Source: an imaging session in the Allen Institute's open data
# A motor cortex neuron that falls silent after success, in a mouse that did not learn

For half an hour a mouse could earn water by raising the activity of one neuron in its motor cortex. It never got better at this, even after control was handed to a second neuron. Four trials in five failed, so rewards came as isolated events, often more than a minute apart, and their slow aftermath could be seen.

The clearest aftermath appeared in a neuron that never controlled anything. During runs of failure it burst again and again, for up to 100 seconds at a stretch. After a reward it was nearly silent for 10 to 30 seconds, and it hardly answered the start of the next trial. Its closest partner, the first neuron chosen to earn water, went quiet with it. Yet the same silence could begin with no reward, which suggests a change in the animal's state rather than a signal of success.

## The circuit and the task

Layer 2/3 of motor cortex combines sensory input with signals about the animal's own movements, and passes the result to the deep layers that command the brainstem and spinal cord. Here 19 hand-picked cells were followed 125 micrometres below the surface of the primary motor area, in a five-month-old female whose excitatory neurons made the calcium indicator GCaMP6s. Activity is given as the percentage rise in fluorescence above a cell's baseline. A cell counts as active when that rise exceeds 50%.

Each trial began with a water port withdrawing and a sound. While the target neuron's fluorescence was above a threshold, the port stepped toward the mouth, faster for larger signals. Eleven steps, or 6 millimetres, within ten seconds brought it into reach, and a lick then released water. A failed trial and its pause took about 15 seconds.

Before the task, the cells were watched for three and a half minutes of rest. Two short runs with the first target followed, 12 trials in all, and gave no water. Then came the two main blocks: 42 trials with the first target and 67 with the second. These yielded 22 rewards.

In other mice the task is learned within minutes. Across 78 sessions, Daie and colleagues (2026, bioRxiv preprint) found that the target's activity roughly doubled by the fortieth trial while most of its neighbours changed little. This session shows the same kind of circuit when that does not happen.

## A neuron that goes quiet after success

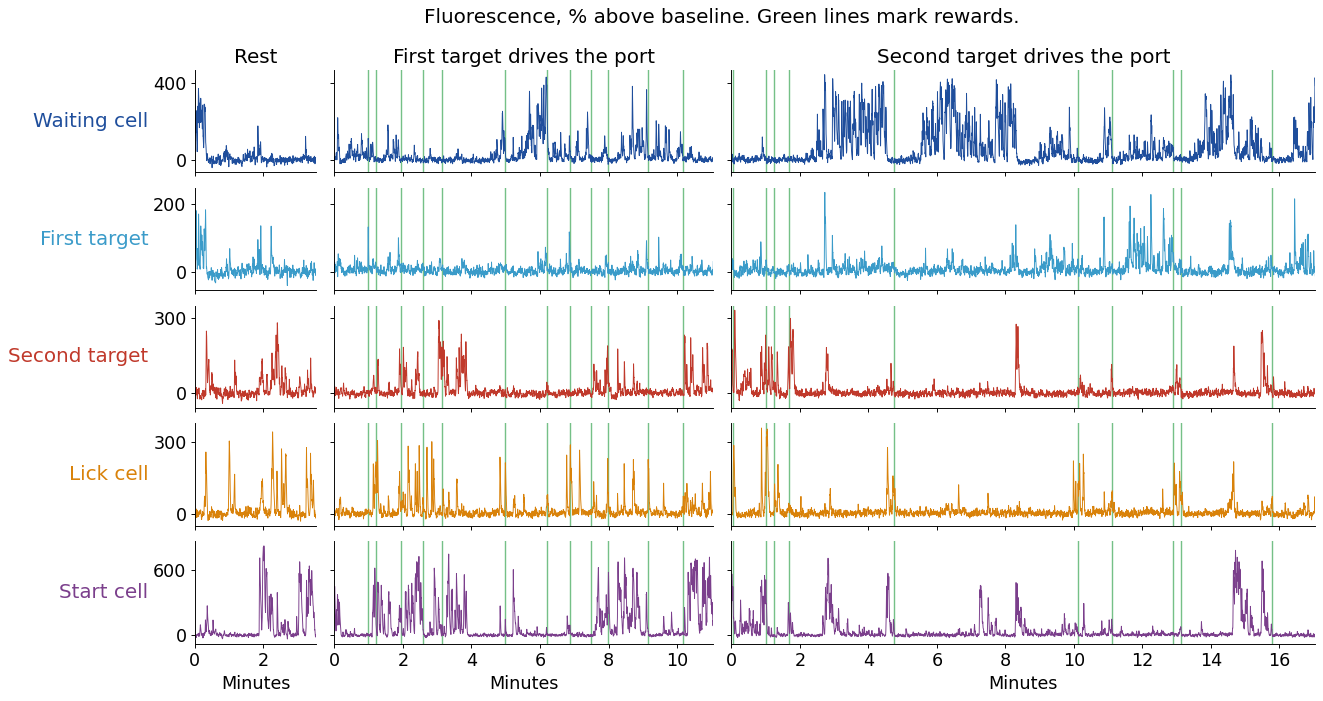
**1. A few cells carry most of the activity, and one of them fires in long episodes.** Four of the 19 cells accounted for 74% of all active time during the task. Fourteen were each active less than 5% of the time, mostly in isolated events. The figure shows the five cells that matter here: the two targets and three others, nicknamed the waiting cell, the lick cell and the start cell.

The waiting cell was the busiest, active 30% of the time. It produced six long episodes lasting 31 to 103 seconds. Within them, bursts of about 300% recurred roughly every four seconds, though too irregularly to be called a rhythm. The four longest episodes fell in the second block, and none of those contained a reward. Some slowly varying input probably holds this cell near its firing threshold.

Small shifts of the brain under the microscope give a rough index of body movement. Apart from the seconds around rewards, they were about as large during the episodes as outside them. The nickname therefore describes when the cell fired, and does not mean that the mouse was unusually still.

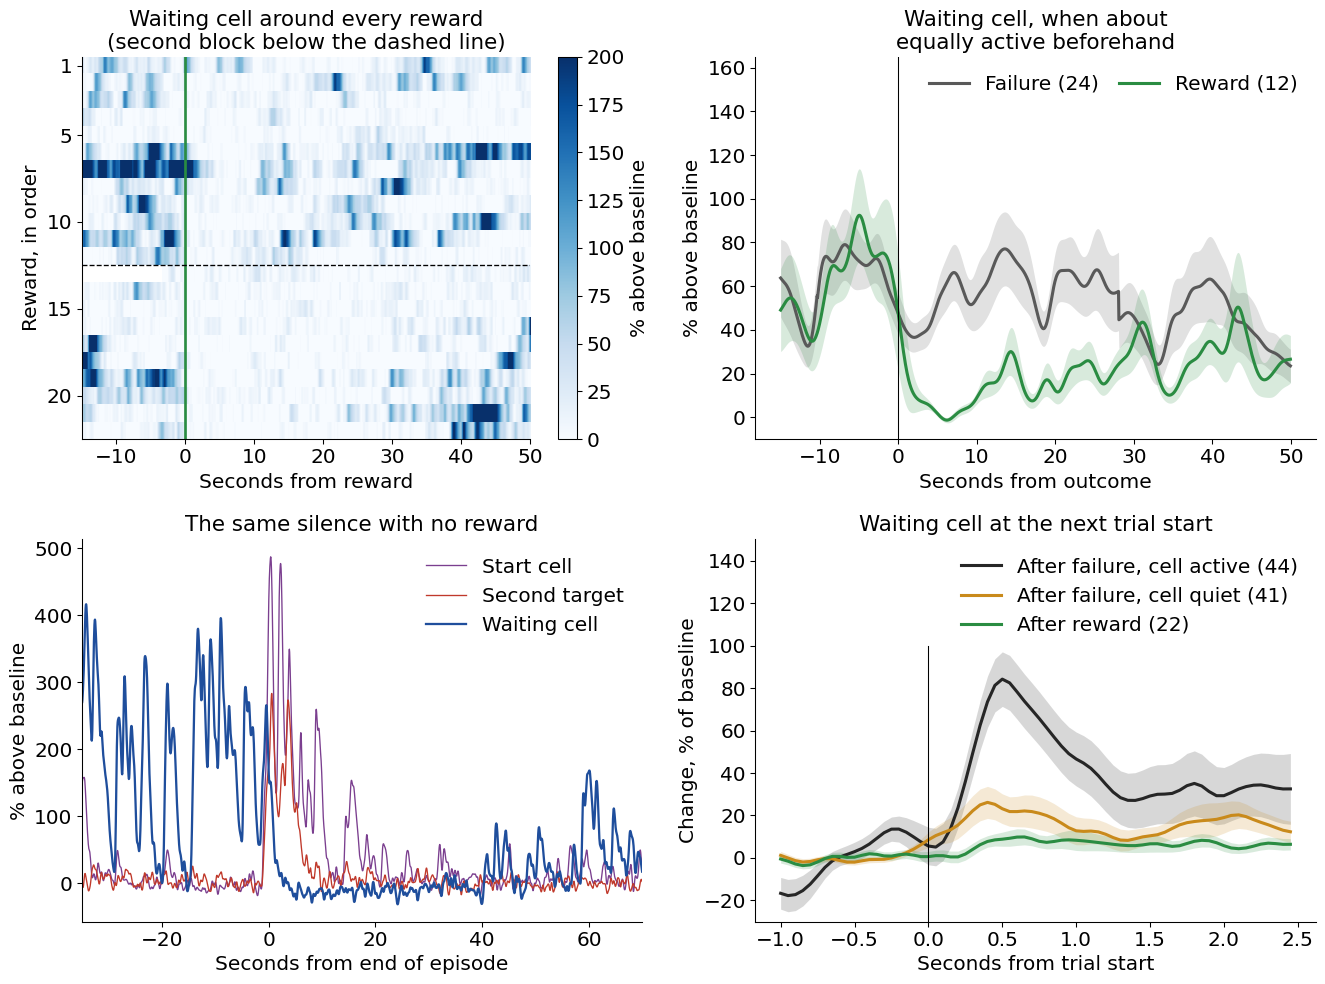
**2. The waiting cell stays quiet for tens of seconds after a reward.** Between 3 and 20 seconds after water, it was active 4% of the time, against 28% at randomly shifted times (p < 0.001). It was still active only 8% of the time at 20 to 30 seconds, and regained its usual level after about 50 seconds. Bouts of licking lasted only a few seconds. The drop appeared in each block, but the long tail came mainly from the second; in the first, bursts often returned after 10 to 15 seconds.

Some rewards, including seven of the ten in the second block, came when the cell was already quiet. The fairer comparison, at upper right, uses only outcomes preceded by similar activity (shading shows standard errors). Across 12 such rewards, the cell's mean signal fell from 73% to 11%. Across 24 matched failures, it went from 73% to 59%. The next large burst came a median of 24 seconds after a reward and 8 seconds after a failure.

The first target followed the same course on a smaller scale, its signal averaging 2% after rewards against an expected 8%. It did so in the second block too, when it no longer had any effect on the port. The other three named cells were not consistently suppressed, and the background fluorescence shared across cells was at its usual level. The brain kept its usual depth, and its small sideways shifts did not account for the silence.

Water was not needed. None of the four longest episodes was ended by a reward. Three stopped abruptly as the start cell burst together with the second target or the lick cell. After one of these, at lower left, the waiting cell stayed silent for 40 seconds with no water at all. It also fell silent both times the port arrived in the short early runs, when no lick registered and no water came.

No dependable trigger emerged, however. Five bursts of the second target came far from any reward while the waiting cell was firing, and only two were followed by a lasting fall. Twenty-seven unrewarded jolts of the brain, somewhat smaller than those at reward, left it unchanged.

Other work offers two readings. In monkeys, some motor and premotor neurons fire more after unrewarded trials (Ramkumar and colleagues, 2016, PLoS One). In mouse whisker motor cortex, about half of layer 2/3 neurons reduce their firing when whisking begins (Sreenivasan and colleagues, 2016, Neuron). The silences without water favour something like the second, a change of behavioural state. My guess is that the mouse is roused, by the arriving port or spontaneously, and that a slowly fading arousal signal either recruits local inhibition or withdraws this cell's drive.

**3. The waiting cell answers a new trial mainly when it is already firing.** Three of the 19 cells responded reliably when a trial began. The waiting cell rose by an average of 34% within the first second, the start cell by 29% and the first target by 6%. Each reached half its peak about 0.3 seconds after the port began to withdraw. The sound followed the withdrawal too closely to say which of the two they were answering.

The waiting cell's response averaged 41% after a failure and 7% after a reward (p = 0.01). Most of this contrast came from the second block; in the first, the averages were 21% and 13%. Much of it reflected the cell's state at that moment, as the lower right panel shows. After failures it rose by about 60% if it had been firing in the previous five seconds, but by about 20% if it had been quiet. After rewards it was always quiet. Among quiet starts the median response was 7% after either outcome, and the difference in averages was not reliable.

The start cell showed no overall loss, responding with 29% after failure and 33% after reward, so news of the new trial could still reach this patch of cortex. But its response after reward was slower and came mostly from the first block. In the second it too tended to shrink, from 31% to 10%, so the loss may not be confined to one cell. The likely explanation is that a quiet waiting cell sits too far below threshold for the input to make it fire. No separate memory of the outcome is needed.

## Just before the mouse acts

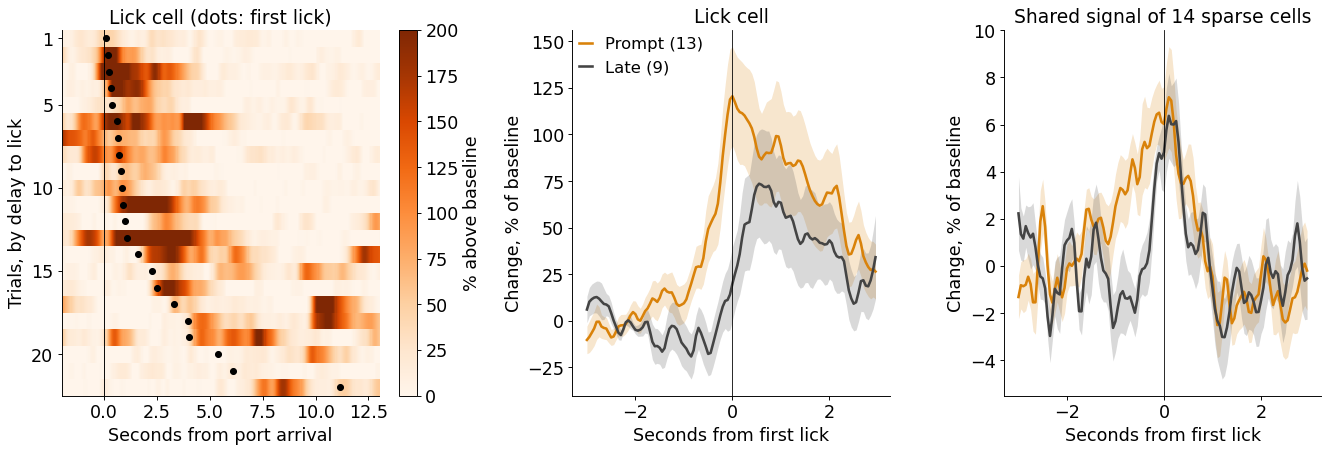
**4. One cell accompanies licking, but does not consistently lead it.** The lick cell rose by an average of 80% in the 1.5 seconds after the tongue first touched the port, and by more than 50% on 14 of the 22 rewards. No other cell came close; the next reliable increase was 8%.

The mouse was often slow to collect its water, taking from 0.1 to 11 seconds after the port arrived. This separates the port's arrival from the act. On the nine trials with delays above 1.5 seconds, the lick cell rose by only 3% at arrival and by 64% at the lick.

Its timing depended on the kind of lick. On the 13 prompt trials it reached half its peak about 0.3 seconds before contact. On the nine late trials it did so about 0.2 seconds after contact, although the slow indicator means that firing began somewhat earlier. Such loose timing fits a cell tied to mouth or body movement in general, which on prompt trials may already be under way as the port approaches. Consistent with a broader role, 29 of its 41 large bursts began away from any detected lick, although licks at empty air would have gone unrecorded.

A faint signal shared by the 14 sparse cells rose earlier. It reached half its height 0.5 seconds before prompt licks and, less certainly, 0.2 seconds before late ones. It peaked at 6 to 7% around contact and was gone a second later. It probably comes from the surrounding mesh of axons and dendrites, and may reflect a broad wave of input as movement begins. The brain also starts to shift at that moment, so part of it could be mechanical. Motion and this shared signal together could explain about half of the lick cell's much larger response.

## Partnerships that were there before the task

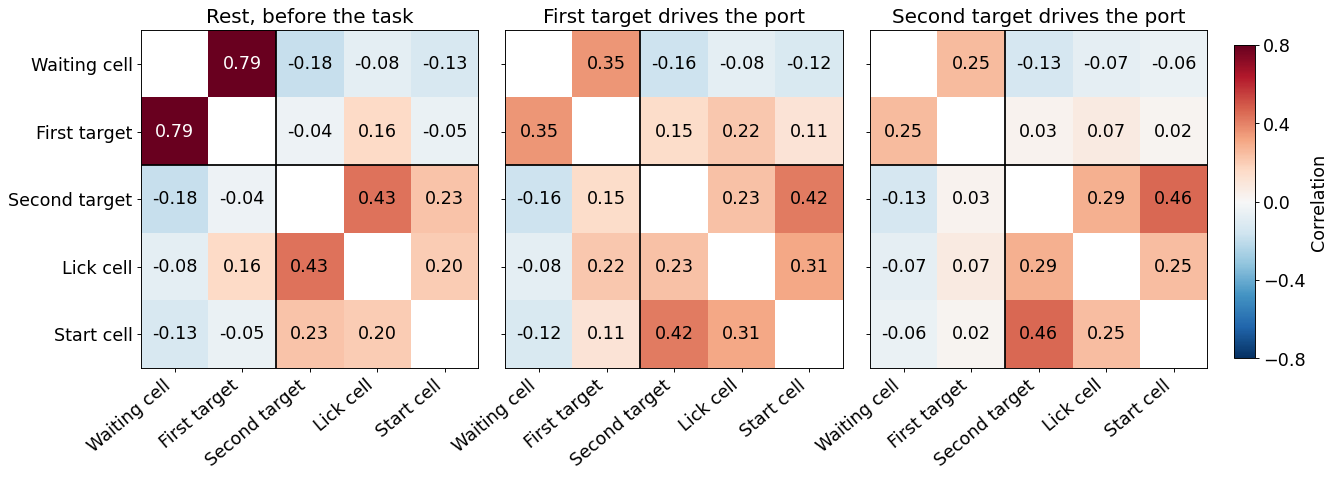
**5. The cells form the same two groups at rest and at work.** The typical pair of cells was almost independent, with a correlation of about 0.05. Against that background two groups stood out.

The waiting cell and the first target were correlated at 0.79 during rest, and at 0.35 and 0.25 in the two blocks. The resting value owes much to one shared episode, and is 0.49 without it. They are not one neuron seen twice: each had large events that the other barely shared, and their moment-to-moment noise was nearly independent.

The second target, the lick cell and the start cell formed a trio, with correlations of 0.23 to 0.46 during the task and similar values at rest. These persisted away from rewards. All three tended to be active when the brain moved, the lick cell most clearly, with a correlation near 0.4 in every period. Movement and shared background accounted for much of the lick cell's link to the second target, and for its first-block link to the first target, but less of the others. Common input related to movement is the simplest explanation for the trio; nothing here demonstrates direct connections.

Across all 171 pairs, the pattern of correlations at rest predicted the pattern during the task (r = 0.57, p < 0.001), nearly as well as one block predicted the other (0.64). The resemblance rested mainly on the named cells, and fell to 0.24 among the sparse ones.

It is tempting to see the two groups as opponents. Once, at rest, the waiting cell's episode ended within a second of a burst in the second target, just as some episodes ended during the task. But the waiting cell's overall correlations with the trio were only −0.06 to −0.18, and not distinguishable from chance. The groups are largely independent, with occasional abrupt handovers.

This arrangement means that rewarding one neuron also rewards its partners. In the three seconds before the port arrived in the first block, the first target averaged 21%, against 6% at random times. The waiting cell, with no link to the port, averaged 86% against 30%. When control passed to the second target, this build-up in the waiting cell was no longer detectable.

**6. Cells keep their preferences while their amount of activity swings widely.** The lick cell's response was 77% in the first block and 83% in the second. The start cell's response was 29% in both. The ranking of all 19 cells by their change at licking was preserved between blocks (rank correlation 0.84), as was their ranking by time spent active (0.91). Rest already predicted that second ranking (0.87). The ordering of trial-start responses was less stable (0.39), as expected when most cells have none.

Over minutes, however, a single cell could look like a different neuron. The waiting cell was active 2% of the time in the first two minutes of the second block, when four rewards arrived, and 42% of the time afterwards. Its trial-start response more than doubled between blocks, from 19% to 44%. A plausible account is that fixed wiring sets what each cell responds to, while the animal's state sets how much of that is expressed. Such swings could easily be mistaken for learning in a short recording.

## Neither target learned

**7. The targets did not increase their activity, and most port steps were probably driven by noise.** The first target earned 6 rewards in its first 21 trials and 6 in the next 21, with no trend in its signal. It was active just 1.4% of the time while it controlled the port, compared with 9% at rest and 6% after it was relieved.

The second target began well, earning 4 rewards in 7 trials, but only 6 came in the remaining 60, one possibly helped by hand. It was active 31% of the time in the first two minutes and 4% thereafter. The experimenter eased the thresholds three times without restoring the early success. This cell's baseline dimmed by 21% over the block, which made the task harder, but it could still produce a 250% burst near the end. It was probably chosen during a lively spell, which then passed.

The link between cell and port was real but noisy. Trials containing a clear calcium event in the target succeeded 13 times out of 20, and other completed trials 9 times out of 88. But the threshold sat only about one and a half standard deviations of measurement noise above baseline. Some 79% of port steps occurred while the target's smoothed signal was within 30% of baseline. They typically followed a flicker about a tenth of a second long, without the slow decay of a calcium event. On the 69 trials in which the target never rose beyond 30%, the port still made a median of 6 of the 11 steps needed.

So the port usually crept halfway toward the mouse even when the neuron was quiet. Any learning rule that strengthens the inputs active before progress or reward would have had a diluted signal to work with. This may have contributed to the failure, though one session cannot prove it. The slow licking suggests that the mouse was also inexperienced or poorly motivated.

## What this adds up to

In this one mouse, a small sample of superficial motor cortex held two groups of cells that predated the day's task. One was tied to movement. The other went quiet for tens of seconds after success. Its busiest member sometimes did so without any reward, and while quiet it barely answered a new trial. Neither target became more active through the rewards it earned.

The strongest result rests on two neurons and 22 rewards. Without measurements of pupil, whiskers or limbs, arousal cannot be separated from posture or from an added effect of the reward itself. Timings relative to behaviour are uncertain by about a tenth of a second. The rig also sent a command to a blue light between trials, with no record of where the light fell; it came after failures and rewards alike, so by itself it cannot explain their difference.

The guess worth testing is that a neuron's existing relationship to behavioural state affects how trainable it is. A cell that fires between rewards may be a poor target, if each success ends the state in which it fires. The second target belonged to the other group and did no better, so that cannot be the whole explanation here.

